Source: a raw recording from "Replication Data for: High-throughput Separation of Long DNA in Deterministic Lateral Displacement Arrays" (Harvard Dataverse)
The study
The authors drive purified, dye-stained DNA of different lengths by pressure through PDMS micropillar arrays and record its lateral position at the inlet and outlet at different flow speeds and concentrations. There are no cells or enzymes; motion is passive polymer transport.

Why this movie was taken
It is one recording of a pressure series with phage lambda DNA (48.5 kbp) at the lower of two concentrations, 6 µg/mL, in 5x TE with 3% beta-mercaptoethanol plus Pluronic, about 22 C. Sample enters along one side, beside DNA-free buffer. Listed pressure is 50 mbar, mean gap speed about 480 µm/s. The view is the array outlet; flow runs bottom to top (inferred). Grey is widefield fluorescence of DNA carrying an intercalating YOYO dye; pillars are unstained (pitch about 18 µm, gaps 2.8 µm, row shift 1/50). 10x, 1.6 µm/pixel. 220 consecutive frames, 101.7 ms apart, 18.82 to 41.10 s of a 60 s recording; exposure 100 ms. Flow start time is unknown. Moving DNA is motion-blurred, and apparent pattern motion can be aliased. Light smoothing, fixed contrast, gamma 0.7; brightness is not comparable between movies.

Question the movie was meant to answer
Where across the array width does the DNA lie at the outlet at this pressure and concentration, and does that distribution change over time?

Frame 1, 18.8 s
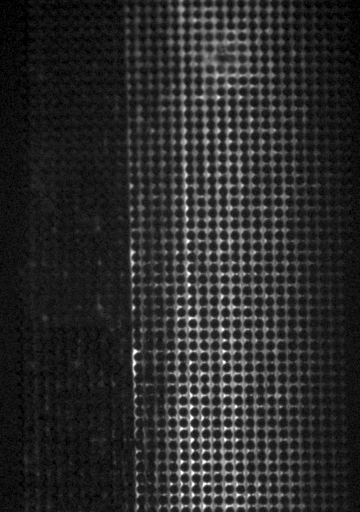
This system is a dilute solution of purified lambda DNA, each dye-labelled molecule a flexible random coil, driven by pressure through a forest of posts. Each row is shifted by 1/50 of the pitch. Molecules that behave as small should weave with the stream, whereas effectively large ones are bumped along the tilted post lines, away from the side where they entered. The usual rigid-sphere estimate puts the threshold near 0.6 µm, below the size of a relaxed lambda coil, but flow at about 480 µm/s probably stretches the coils faster than they relax, so their effective size is uncertain. The experiment asks where the DNA exits and whether that position holds.

DNA already fills the outlet, so transport was established before this frame. The molecules occupy a broad band, densest in its middle columns, fading gradually on one flank and ending abruptly at a single post column on the other. Between that bright edge and the core lie several DNA-poorer columns. The edge and brightest files drift sideways downstream by roughly the array tilt, which favours displacement along posts. Faint signal beyond the edge suggests little DNA there. The 100 ms exposure blurs moving coils, so individual paths and steadiness cannot be judged yet.

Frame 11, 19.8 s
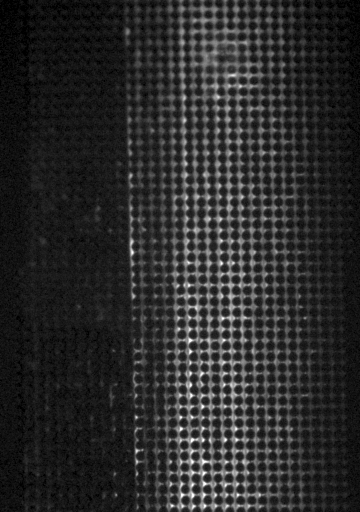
The DNA keeps exiting in the same lateral band, with its dense core, poorer columns and sharp edge all on the same post columns. The outlet distribution is therefore steady over this second, even as the DNA within it is replaced.

That supply is uneven along the edge. A concentrated patch of DNA held near one post for about 0.3 s, and then bright stretches appeared progressively further downstream, while the posts behind it were left outlined by thin curved signal. If this is one moving parcel, it covered about ten rows, or roughly 200 µm/s. That is plausible because flow slows in the wider spaces between gaps, although 100 ms sampling leaves its identity uncertain. Probably stretched or entangled coils lingered in slow flow beside the posts and then slipped free, but a brief local surplus of DNA would look similar.

Sparse bright spots just outside the edge now confirm that a few molecules travel there, so the boundary is steep but not absolute.

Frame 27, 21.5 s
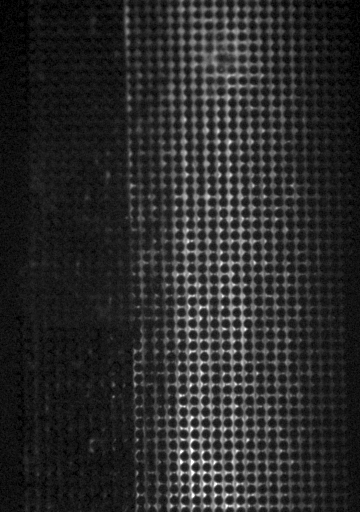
The DNA along the sharp edge is delivered in pulses, while the broad core keeps a steady supply. The DNA-rich stretch seen mid-edge at 19.8 s advanced downstream along the same post line and left the mid-edge depleted. By 21.5 s the strongest edge signal lies at the downstream end of the view. It covered roughly 20 rows in 1.7 s, again near 200 µm/s, and this steady advance strengthens the case for one travelling parcel, though aliasing remains possible. Because it stayed on the edge line, its molecules were probably still being displaced along the posts.

Upstream of the depleted stretch, DNA kept outlining the same few edge posts throughout. Some molecules may be hooked there or held in slow flow, but continual replacement by passing DNA would look the same. Where the edge is depleted, some DNA lies one column inward, so the boundary is locally less sharp. The core and its gradual flank stayed on the same columns, so the overall outlet position is stable even though edge loading fluctuates within seconds.

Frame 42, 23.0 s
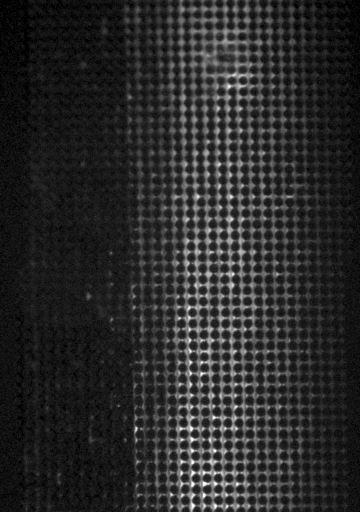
The DNA-rich parcel on the edge line has now left the view, and little has replaced it behind. Between about 22.0 and 23.0 s the downstream edge faded until it was scarcely brighter than the columns just inside it. This supports the reading of a passing pulse rather than a permanently crowded edge. The boundary with nearly DNA-free buffer stayed on the same post column, so fewer molecules follow that line but its position has not moved.

A second, weaker pulse has entered from upstream. It came into view at about 21.8 s and advanced some seven rows by 23.0 s, near 100 µm/s, about half the earlier parcel's pace. Its even travel makes it a new supply of DNA arriving along the line, rather than coils building up at one post.

The core kept its columns. Within it, near the outlet, DNA marks sideways links just upstream of an irregular patch in the lattice, as it has since the first frames. A partly blocked gap, perhaps with trapped DNA, could divert flow there, but the downstream pattern shows no lasting displacement.

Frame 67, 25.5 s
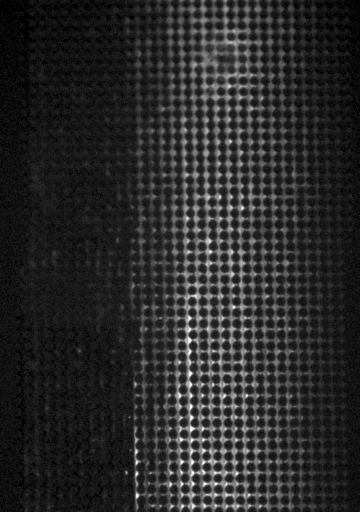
A second, weaker DNA pulse has travelled along the edge line, and a third is now entering behind it. The DNA that had been brightening around upstream edge posts advanced about 12 rows between 23.0 and 25.1 s, roughly 100 µm/s, about half the earlier parcel's pace. It briefly outlined one post as a bright arc at 24.3 s, then thinned. Slower travel with post-hugging signal fits coils that repeatedly linger at posts and spread apart, though successive molecules and aliasing remain possible. By 25.5 s, DNA forms a nearly continuous file along the upstream edge.

Contrary to the earlier note, the core's supply is not fully steady: its column nearest the edge became a concentrated file that extended downstream at a similar pace. Near the outlet the edge file is so depleted that the visible boundary lies about one column inward, probably from reduced supply rather than changed displacement, since upstream DNA still follows the same line. Sideways links by the irregular patch persist, favouring a fixed partial obstruction.

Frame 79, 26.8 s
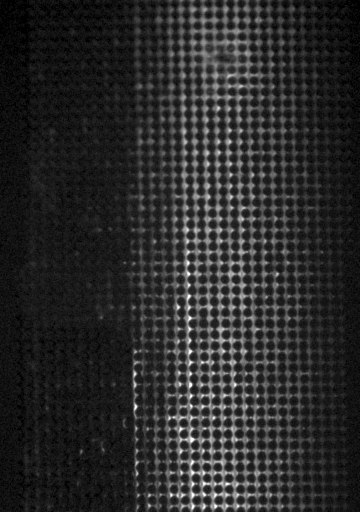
The third DNA pulse is travelling up the edge line, while the weak DNA ahead of it is turned inward at one post. The dense body advanced five to six rows between 25.5 and 26.8 s, near 80 µm/s, without stopping. Its faint leading DNA reached a particular edge post by about 26.1 s, and the visible front stayed there through 26.8 s. DNA at that post links sideways to the next column, DNA lies in that inward column just downstream, and little follows the edge immediately beyond. Molecules arriving there are therefore probably stepping one column inward rather than all being held. A misshapen post could steer them, as could their position in the stream.

The core's concentrated file reached several rows farther downstream without changing column, so more DNA uses that path while its lateral position holds.

Outside the edge, a few isolated molecules or small clusters still travel, some appearing as short arcs curved around posts. These probably are stretched DNA sliding past or briefly draped over posts, though motion blur would trace similar arcs. They remain rare, so the boundary stays steep.

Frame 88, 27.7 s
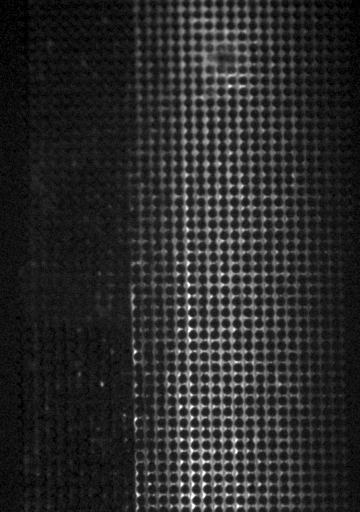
The third DNA pulse has passed the post where its weak leading edge had stopped, and it continues along the edge line. The dense body advanced about six rows between 26.8 and 27.7 s, near 115 µm/s, and crossed that post without a measurable halt. The earlier stationary front was therefore not a blocked pulse: weak leading DNA leaves the line there, whereas much of the dense body stays on it. The formerly continuous file has broken into a leading stretch, a depleted stretch and post-hugging clusters, so molecules within one pulse travel unequally.

Just outside the edge, DNA first seen as an arc around a post remained as a spot in the space between that post and the next through 27.7 s. Freely carried DNA should pass a row in well under 0.2 s, and molecules are rare there, so this is probably one molecule or small cluster lingering in the slow flow between successive posts, or briefly hooked.

The core's concentrated file extended about four to five rows farther downstream in the same column. The edge column also held, so loading varies while lateral position stays stable.

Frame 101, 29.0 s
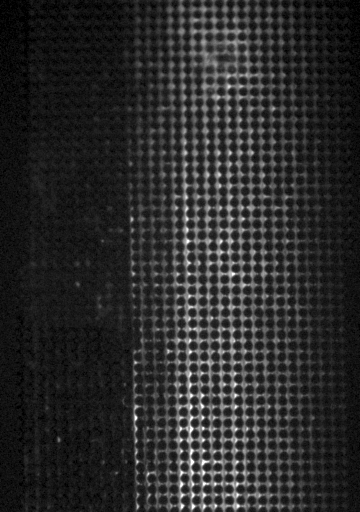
The third edge pulse is spreading as it travels, while a fourth builds behind it. Its DNA-rich body advanced six to seven rows by 29.0 s, near 90 µm/s, and became longer and fainter. The depleted stretch behind it also moved about five rows downstream, and that shared motion supports DNA being carried along the edge line over a fixed flow pattern. Unequal speeds of molecules at different distances from the posts would stretch the pulse this way. Upstream, scattered clusters have merged into a nearly continuous file.

Beside the edge, the lingering molecule rounded the outer side of one post at about 27.8 s. It settled in the next space downstream until about 28.9 s, then was seen as a faint arc passing the following post. It is therefore moving on post by post rather than staying attached. Farther outside, another molecule slowed, stopped between two posts at about 28.4 s and began creeping sideways toward the core, as DNA would when it is about to step one column inward.

The core and edge remain on the same columns, so the outlet position is still stable.

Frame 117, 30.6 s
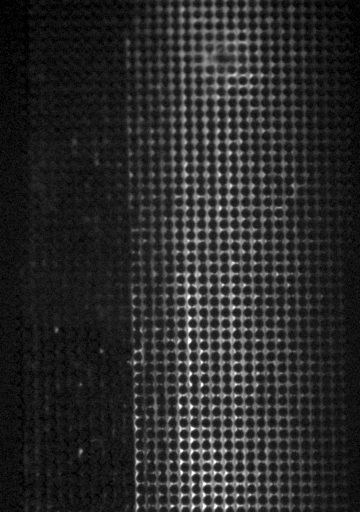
Single DNA molecules outside the edge are now seen stepping one column inward. The molecule beside the edge entered the space behind the next post at 29.1 s, stopped there, and crept sideways by about half a column toward the core. By 30.2 s it had joined the edge file. A second molecule three rows farther on was visible at the same time, so the first did not jump ahead. Farther out, the molecule that stopped at 28.4 s crept inward in the same way and moved on one column in by about 29.5 s. Such a halt followed by a sideways crossing is the inward step of zigzag transport, not lasting attachment.

Others kept to their tilted lines. One advanced about ten rows in 1.6 s, roughly 110 µm/s, consistent with displacement over that distance.

On the edge, the fourth pulse's body advanced nine to ten rows, near 100 µm/s, past the post where weak leading DNA again linked sideways to the next column. The faint leading DNA of the third pulse ran ahead about 15 rows, near 165 µm/s, almost to the outlet. Edge and core columns held, so lateral position remains stable.

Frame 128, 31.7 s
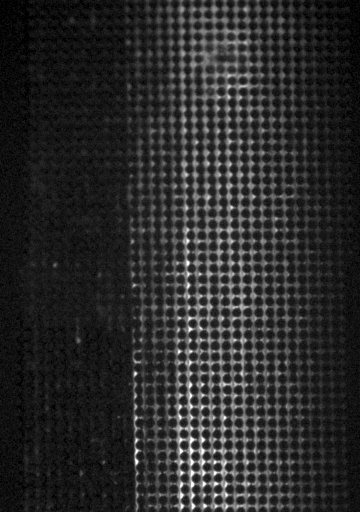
The rare DNA molecules outside the edge are mostly travelling along the tilted post lines, each at its own pace. Five could be followed: two advanced six to seven rows, one about ten, and a side-by-side pair about eleven, or roughly 100 to 190 µm/s. All drifted sideways by about the post tilt. Most stayed compact through nearly continuous exposures, so aliasing is unlikely for them. Another stopped between two posts at about 31.0 s and is creeping toward the core, apparently beginning an inward step.

On the edge, the fourth pulse thinned into separate clusters as its leading part moved downstream. A fifth, denser pulse entered at about 31.0 s and is filling the file behind it. At the post where leading DNA stops, an arc persisted throughout; passing DNA continually replaces it, or some stays there.

The core's concentrated file reached several rows farther along its own column. Upstream, the next column toward the edge has also brightened since about 30.8 s and is now nearly as bright as the file over about a dozen rows. More DNA is therefore arriving one column nearer the edge, while the edge itself held its line.

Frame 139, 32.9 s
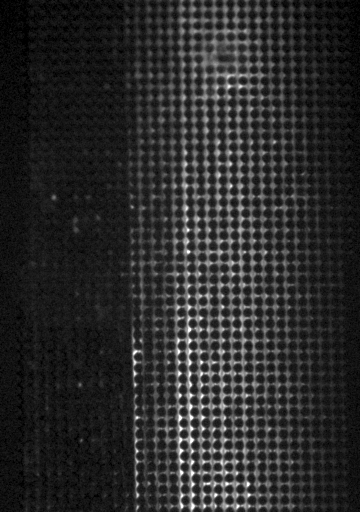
The fifth and densest recent pulse is arriving at, and beginning to pass, the post where leading DNA usually stops. Its body advanced about eight rows between 31.7 and 32.9 s, near 120 µm/s, so scattered clusters ahead of that post gave way to a compact, brighter file. Until about 32.6 s the weak DNA ahead of it stopped at the post and linked into the next column inward. By 32.9 s the dense body had reached the post and signal extended past it. The post became no brighter than the arriving file, so this is better read as a pulse passing through than as DNA piling up.

Outside the edge, two molecules advanced five to six rows, near 80-90 µm/s. The molecule earlier drawn into a streak covered about eleven rows, near 180 µm/s, and overtook a slower one on the same tilted line at about 32.1 s. Its later two-lobed arc beside a post fits stretching, a close neighbour, or blur.

In the core, the brightening one column nearer the edge spread downstream to about the middle of the view, at roughly the pace of the other slow files. The edge line held.

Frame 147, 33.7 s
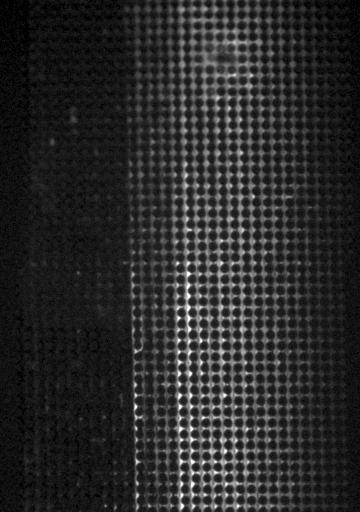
The fifth edge pulse is moving through the post that turns leading DNA inward, and part of it is splitting there. The dense body advanced four to five rows, near 100 µm/s, and the file beyond the post filled by about five rows, so most of this DNA stayed on the edge line. At the post itself the signal became a compact sideways link through 33.4 s, then thinned by 33.7 s to a narrow U around the upstream face of the next post, its arms trailing downstream on both sides. DNA passing that post on either side, or one coil draped over it, would give this shape; blurred successive molecules would too. Roughly six rows upstream, a second sideways link brightened and stayed put, so such sites recur along this line.

Outside the edge, two neighbouring molecules set their own pace. One covered nearly ten rows, about 210 µm/s, while a compact one made five. The faster one repeatedly looked elongated and kept the post tilt.

In the core, the brightening one column nearer the edge continued downstream, so two columns now share the densest signal. The edge line held.

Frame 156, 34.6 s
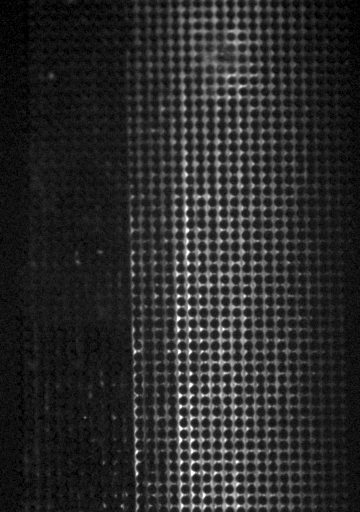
DNA past the crossing post keeps travelling along the edge line while a sixth pulse arrives there behind it. The fifth pulse's body advanced five to six rows, near 100-120 µm/s, and spread into a thinner, longer stretch. The cluster six rows upstream of the post has moved on, covering about six rows, near 125 µm/s, to reach that post by 34.6 s. At the post, the U became a sideways link by 33.9 s and an outline around most of a post by 34.6 s. Newly arriving DNA passing on both sides explains this without one molecule being held throughout.

Outside the edge, one molecule advanced only about one row while another covered about six and nearly caught it; by 34.6 s they form a two-lobed arc beside one post. Two-lobed shapes, including the earlier one, may therefore be neighbouring molecules rather than one stretched coil. The faster molecule of the earlier pair kept near 210 µm/s to the outlet. Another has been halted between two posts since about 33.8 s and is creeping toward the core.

The core's extra column nearer the edge extended to mid-view and beyond, so its lateral edge is one column fuller, while the outer edge held.

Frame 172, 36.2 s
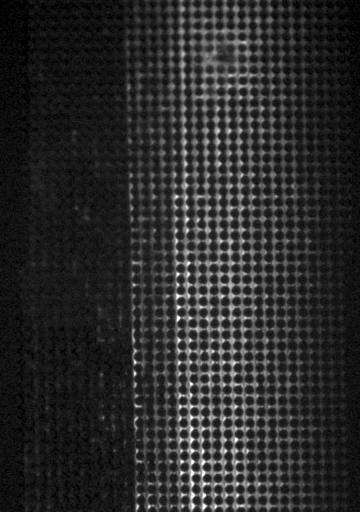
Successive DNA pulses pass the same edge post, each losing some DNA inward there. The sixth pulse moved on about twelve rows, near 130 µm/s, and spread toward the outlet. Between pulses, around 35.1-35.9 s, a sideways link marked the post and DNA lay in the next column inward just downstream, while the edge beyond it was weak. The seventh pulse then advanced about ten rows, near 115 µm/s, reached the post, and the file extended about two rows past it by 36.2 s. Repeated crossing at one post suggests it is misshapen or that most edge molecules reach the same critical position there. Far upstream a depleted stretch has entered behind the seventh pulse.

Outside the edge, the two-lobed arc separated along the flow: its leading lobe advanced about eleven rows, near 120 µm/s, its trailing lobe about five. This supports two neighbouring molecules over one stretched coil, assuming identities were followed correctly.

In the core, the concentrated file has now reached the outlet in its own column. Newly arriving DNA is again brightest one column farther from the edge, as the extra supply nearer the edge ends upstream. The edge has not moved.

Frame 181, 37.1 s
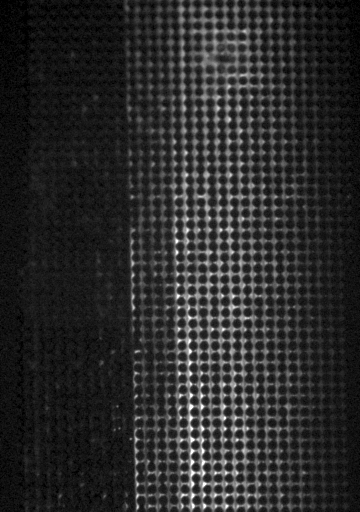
The seventh DNA pulse is moving on along the edge line as a group, followed by the depleted stretch that entered behind it. Its rear advanced about seven rows, near 140 µm/s. The depleted stretch had been upstream of the crossing post at 36.2 s and spans it by 37.1 s, so it was carried in by uneven supply rather than opened by release at that post. The post beyond lost its sideways link at about 36.5 s as the pulse passed, so DNA collects there only briefly. The post-hugging DNA behind advanced about five rows, near 100 µm/s.

Outside the edge, one compact spot stopped between two posts from about 36.3 to 37.1 s, but it crept nearly half a column toward the core meanwhile. That is an inward step under way rather than a snagged molecule. Farther out, another advanced about seven rows over the same interval, so the hold-up is local rather than a slowing of the flow.

In the core, the newly arriving DNA, one column farther from the edge, extended about seven rows along that column. This supports a supply change upstream rather than sideways migration. The edge line held.

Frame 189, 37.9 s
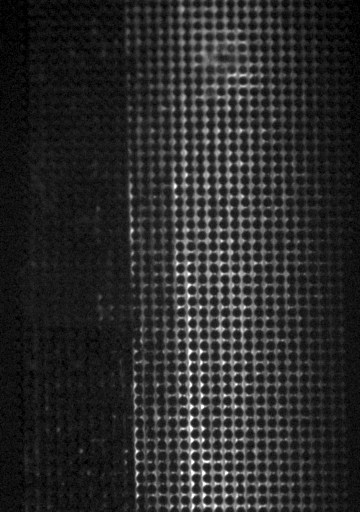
The seventh DNA-rich stretch keeps travelling along the edge line and lengthening. Its leading part advanced about five rows, near 110 µm/s, and its rear only three to four, so molecules within one pulse move unequally, as differing distances from the posts would produce.

Within the depleted stretch behind it, DNA marked the same edge post with an arc until about 37.6 s, then thinned there. Weak signal now lies just downstream, mainly one column inward, so the little DNA reaching this post probably stepped into the neighbouring column. Independent supply of that column would look similar. Further upstream, DNA has closed into a fuller file.

Outside the edge, two molecules advanced about four to five rows, near 100 µm/s, one ending as arcs around successive posts. The halted spot has left its place after creeping about halfway to the next column inward, consistent with a completed inward step.

The core's newer concentrated column extended about five rows without shifting sideways. The edge line held, so the exit position remains stable while loading fluctuates.

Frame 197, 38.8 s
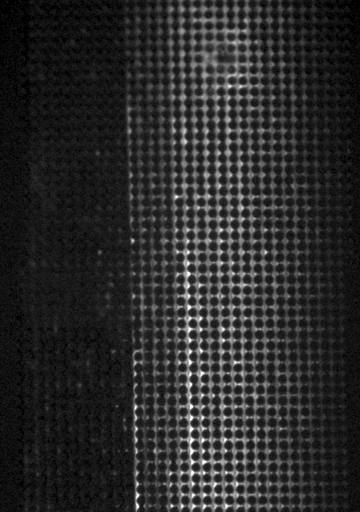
Weak DNA on the edge line is again being turned inward at one post while the seventh pulse moves on and thins. Leading DNA of the next file reached this post by about 38.0 s and outlined it with an arc. At 38.8 s the visible front was still there, with only weak signal beyond and some DNA in the next column inward. This is the crossing post seen before. The seventh pulse's front advanced about six rows, near 120 µm/s, but its trailing spot only two or three, so the pulse is still lengthening.

Outside the edge, one molecule advanced about five rows, near 100 µm/s, at a fairly even pace. Another stayed between two posts until about 38.4 s, drew into a faint arc, and by 38.7 s was one column inward and about one row downstream. It had therefore stepped inward rather than simply let go.

The core's newer concentrated column extended about three rows without shifting sideways. Edge and core columns held, so exit position remains stable.

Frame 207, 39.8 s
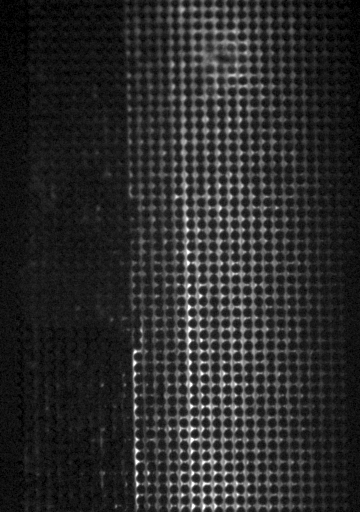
The edge front remains at one post because arriving DNA there is crossing into the next column inward. From 39.5 s, DNA curled from the post's sideways link around the neighbouring post downstream, then extended two to three rows along the inward column. Meanwhile an eighth, dense pulse kept advancing behind it, four to five rows at roughly 75 µm/s, so the file became fuller and more continuous and had reached the post by 39.8 s. The crossing molecules probably follow the stream like smaller particles, losing one step of displacement, though a misshapen post could steer them too.

The seventh pulse's rear advanced about four rows, near 70 µm/s, widening the depleted gap.

Outside the edge, two molecules advanced about four and seven rows, again unequally. Elongated signals appeared upstream from 39.5 s; together they span more than the roughly 20 µm of one dyed lambda molecule, so they are probably blurred or several molecules.

The core's concentrated column lengthened by about five rows. Overall exit position held.

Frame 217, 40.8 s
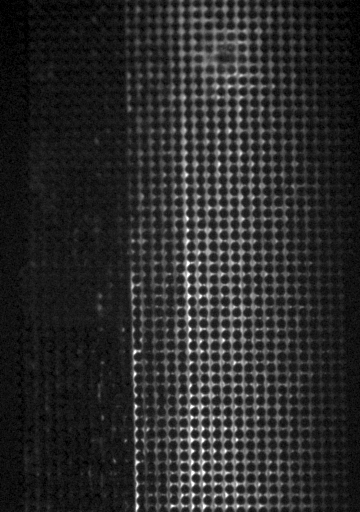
The eighth pulse has passed the crossing post, and most of it continued along the same displaced path. Its dense body reached the post at about 40.0 s. Signal crept about two rows beyond by 40.3 s, then extended quickly; by 40.8 s the front lay about seven rows downstream, averaging roughly 120 µm/s. The post kept its sideways link throughout, fed by passing DNA. DNA still curled into the inward column until about 40.6 s, then faded. Inward stepping therefore took much of the weak leading DNA but little of the dense body, which suggests that molecules nearer the posts or effectively smaller ones turn inward while the rest are displaced. A shorter link now marks the new front.

The seventh pulse moved on, its rear advancing about eight rows, near 140 µm/s.

Outside the edge, DNA again travelled unequally, some by about seven rows and some by four to five.

Core and edge columns held: loading fluctuates, but DNA's lateral exit position has stayed essentially stable.

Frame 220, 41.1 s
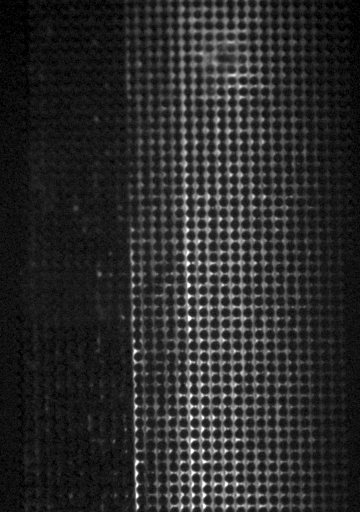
The eighth pulse kept moving in its displaced path while DNA still passed the crossing post behind it. Over 0.3 s the bright front advanced about two rows, roughly 120 µm/s, and the sideways link that had marked it faded, so that pause was brief. At the crossing post the link weakened by 41.1 s to a partial outline, and the file behind became patchier, as expected when the supply of passing DNA varies.

Outside the edge, three molecules moved about two rows each and another only about one, so unequal travel persists.

The interval is short, but edge and core stayed on the same columns. Across this recording DNA leaves in one broad band with a steep edge. Its position is steady while loading fluctuates, mainly because DNA-rich and DNA-poor stretches arrive from upstream. Local inward steps modify them, most visibly at one post. The tilted edge supports displacement, but the view covers only about 46 rows, less than one full 50-row shift, so without the inlet it cannot measure total displacement.

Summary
Pressure drives flexible, dye-labelled lambda DNA coils through tilted rows of posts. Small particles should zigzag with the stream, while those larger than a critical size are bumped along the tilt (PMC7770818). From 18.8 to 41.1 s, DNA left in one broad band with a dense core, a gradual flank on one side, DNA-poorer columns on the other, then a steep tilted edge.

Loading fluctuated along the edge as about eight DNA-rich pulses, separated by depleted stretches, came in from upstream and travelled through at roughly 80 to 200 µm/s. One post repeatedly showed a fixed front, but dense pulses crossed it without a measurable halt. Weak DNA ahead of them turned there into the next column inward. Averaged over the recording, edge signal above background falls by roughly 40% within one row at this post, while the inward column gains. Edge DNA also moves faster just beyond it, about 135 instead of 100 µm/s, which would explain part of the fall.

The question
The movie answers clearly where most DNA lies, and partly whether that changes. The edge lies about one third of the way across the array from the DNA-poor side. The core spans roughly one half to two thirds across, and signal fades toward the opposite wall. Edge and core lines stay on the same post columns for 22 s. Two changes are real but temporary. Near the outlet the edge line emptied to background between about 26 and 30 s, so the boundary lay one column inward until DNA returned at about 31 s. In the core, the column one nearer the edge brightened by about a fifth, entering at 30.8 s and ending upstream at about 34.8 s, and this moved through at about 100 µm/s, weakening toward the outlet. Position is therefore stable to within about one column, while loading is not. The movie cannot show total displacement, stability before or after this window, or pressure and concentration effects.

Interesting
First, isolated molecules outside the edge often stop between two successive posts, creep sideways and continue one column nearer the core. Of 79 halts lasting at least 0.5 s, 66 drifted inward and 4 outward, so most halts are slow inward steps rather than attachment. At least three other molecules crossed the whole view, about 46 rows, on one line, where a particle following the stream should step about once per 50 rows. DNA therefore probably moves by a mixture of displacement and occasional inward steps. Longer views with high-speed imaging would give the step rate for each molecule.

Second, the same edge post is an inward crossing site for much of the recording. It may be misshapen, or most edge molecules may reach the critical position there. I am confident of the site, not the cause. Imaging the posts and repeating the run in another device would help.

Third, DNA speed differs across the band. Signal moves at about 100 to 120 µm/s along the edge and the core's outer columns, mostly 150 to 210 within the core and about 220 in the gradual flank. The two bright lines may therefore be bright partly because DNA is slow there, as displaced coils close to posts would be. Alternatively they reflect the inlet profile, or intact and fragmented molecules. Imaging the inlet and sizing DNA collected from each zone would test this.

